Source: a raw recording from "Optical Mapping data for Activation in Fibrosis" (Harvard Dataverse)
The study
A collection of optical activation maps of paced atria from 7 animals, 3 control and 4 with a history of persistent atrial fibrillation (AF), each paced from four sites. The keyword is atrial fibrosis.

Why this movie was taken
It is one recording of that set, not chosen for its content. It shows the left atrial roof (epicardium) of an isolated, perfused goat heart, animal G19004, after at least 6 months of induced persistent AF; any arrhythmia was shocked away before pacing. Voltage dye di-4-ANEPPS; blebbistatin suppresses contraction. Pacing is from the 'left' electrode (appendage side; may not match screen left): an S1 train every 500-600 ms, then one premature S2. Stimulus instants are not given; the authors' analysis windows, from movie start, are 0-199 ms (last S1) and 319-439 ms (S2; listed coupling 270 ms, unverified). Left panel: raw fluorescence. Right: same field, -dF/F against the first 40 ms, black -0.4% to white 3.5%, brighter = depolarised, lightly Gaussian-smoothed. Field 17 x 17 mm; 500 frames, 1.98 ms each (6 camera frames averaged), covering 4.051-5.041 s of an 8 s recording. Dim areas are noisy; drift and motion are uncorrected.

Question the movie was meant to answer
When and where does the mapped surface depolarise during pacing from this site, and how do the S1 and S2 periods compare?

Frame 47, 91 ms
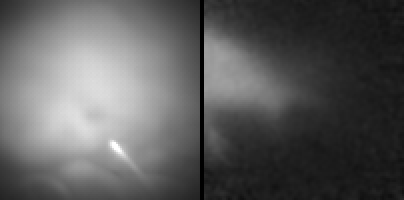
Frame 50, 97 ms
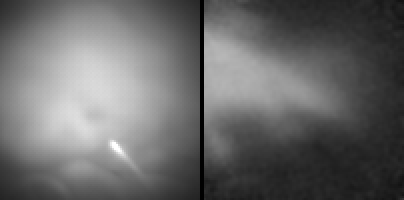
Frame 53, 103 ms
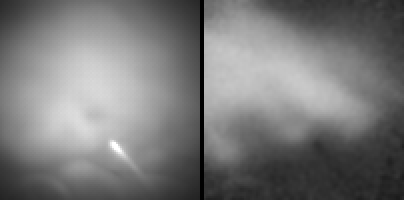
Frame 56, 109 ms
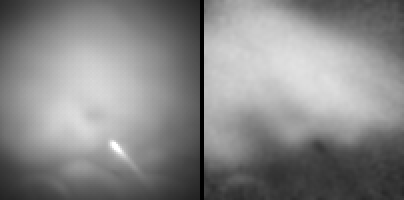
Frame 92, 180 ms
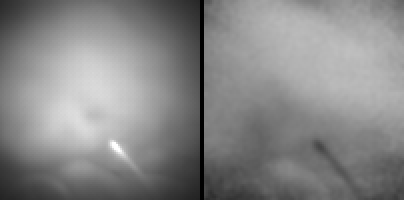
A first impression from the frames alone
Tissue that fires early in S1 is the tissue that fails in S2. Seen: S1 raises the lower entry wedge and marginal patch within about 30 ms of entry. In S2 they show only a slow, smooth rise to about a fifth to two-fifths of S1 height, with no upstroke of their own. The S2 edge at the entry margin also lies a few millimetres inside tissue that S1 excited in its first frames, so it does not simply follow S1's slow lower flank. Inference: the block is mainly functional, in tissue with a low conduction safety margin or long refractoriness, not a fixed insulating line. Firing early in S1 gave these cells as much recovery time as any, so activation order alone does not explain the failure. One alternative is that S2 reaches the patch by a different route from S1, or that its feeder outside the field blocks.

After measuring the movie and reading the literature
Early-firing atrial patch nearly drops out of premature beat
In one premature beat in one of six goat atria, a patch that fires early in the regular beat gives only a fifth to a quarter of its usual signal; whether that remainder is its own weak firing or signal spilling over from neighbours, and why it fails, could not be settled.

What could not be shown comes first. I tried to prove that the failing patch has no upstroke of its own, using a spill-over model of neighbouring tissue. The model fits clearly conducting tissue as well, and it absorbs an added response of 30% of S1 when timed with the neighbours. It proves nothing, and I withdraw it. The remaining signal may be spill-over or a weak true response.

What is seen, in one premature beat of 1 of 6 movies: a regular beat enters at the left margin as a wedge, and a separate margin spot lights up below it. The lower wedge fires at 86 ms and the patch at 95, before the core at 101 ms. In the premature beat the core keeps 0.84 of its amplitude, but the patch falls to 0.21 and the lower wedge to 0.32; allowing for the tail of the regular beat, 0.27 and 0.38. Peak upstroke rate falls to 0.24 and 0.30. The raw panel shows the same, without image shift. So tissue early in S1 does lose most of its S2 response. The reader's 'slow' is wrong for the patch: rise 28 ms against 25. The reader's edge offset is about 2.5 mm by midpoints and 1 mm by threshold, and the early S2 streak ends within about 1 mm of S1's flank.

Cause is untested. A weakened premature beat fits: its streak is 0.35-0.83% against 1.23-1.74% in S1, the margin spot is missing, and 270 ms is the shortest captured left coupling in one AF goat. The patch does not repolarise clearly later (272 against 269 ms), so long refractoriness is not shown; residual depolarisation before S2 is slightly higher there. A fixed boundary bypassed by S1's margin route, or a partial-thickness response, remains open.

Elsewhere: G19013, 1 of 5, loses amplitude at entry but fires; none of the five shows early tissue at 0.3 or below, and the link between S1 order and S2 loss has the opposite sign in four of five.

The nearest paper, Lange 2021, reports expanding slow conduction and new block in S2, and no significant block for left pacing in an unnamed animal. Site-dependent amplitude loss is known in human atria. What is left is a single local case. Stepped intervals, the other three sites and a wider field would test it.

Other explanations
1. Partial or graded response: some layers or fibres fire in S2 (about 25%). For: normalised rise near S1's; graded edge (sigma 2.7-3.0 mm against 0.8-1.25 mm for the S1 flank); a sharp edge blurred at 0.6-1.5 mm predicts only 0.00-0.03 in the patch; patch leads the kernel by 4 ms; a 30% response would pass unseen by the kernel. Against: signal ahead of the S1 front reaches 0.23-0.27 at 3-6 mm when 71% of the field is active, as large as the residual, though that bound contains the tissue's own foot.
2. Fixed poor coupling under the wedge, bypassed in S1 by the margin route (about 20%). For: S1 is slow across this flank, the early S2 streak stops within about 1 mm of it, separate margin spot. Against: amplitude is also lost inside the wedge, which S1 enters at once (0.46).
3. Longer APD in the patch (about 2%): 3 ms difference only.
4. Shortest interval at proximal tissue (about 2% as sole cause here): fits G19013 (244 ms entry, 299 far side); in G19004 half-time interval medians are 287-291 ms in classes below 0.6 and 289-295 above. 
5. Motion, bleaching or scaling (about 1%): checks.

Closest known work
Nearest: PMC8496790 (opened, whole text): same preparation, probably this dataset; S2 expands slow conduction and can add block lines. Left as new: amplitude dropout, in one beat, of tissue that is early in S1.
PMC5639376 (opened, passages): human left atrial voltage falls at some sites and not others as S2 coupling shortens, with unipolar loss. Same site-dependent loss; differs in electrodes and sparse sites, and the passages I read do not relate it to S1 order.
PMC13213602 (opened, passages): human right atrial delay with extrastimuli 10 ms above ERP; no amplitude.
PMC4533242 (opened, passages): premature-stimulus unidirectional block at thickness change, canine infarct border.
PMC7074567 (opened, passages): block and endo-epicardial asynchrony rise in extrasystoles; bears on rival 1.
PMC8181407 (opened, passages): human atrial amplitude restitution; no spatial block.

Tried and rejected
Spill-over kernel as proof of no local upstroke: withdrawn after the conducting-region and injection tests; the S1 predictions quoted from a check do not rescue it, since injected responses fit as well. Sharp-edge Gaussian blur as proof of a local response: not decisive, because S1 signal ahead of the front has long tails. Two-trace mixture: poor fit (R2 0.82). APD dispersion: rejected. Field-wide S1-order rule: rejected (+0.20; -0.41, -0.21, +0.65, -0.36, -0.42 in the five other movies). S2 times in the patch are not used as activations. 
Could processing cause it? Six-frame averaging and 1.4 ms smoothing are too short to remove a 25 ms upstroke, and the raw panel shows the loss. Tail subtraction shifts the ratio from 0.21 to 0.27. Optical signals sum over depth and scatter sideways, which is exactly why the residual cannot be assigned. The excerpt holds one S2, so repeatability is untestable.

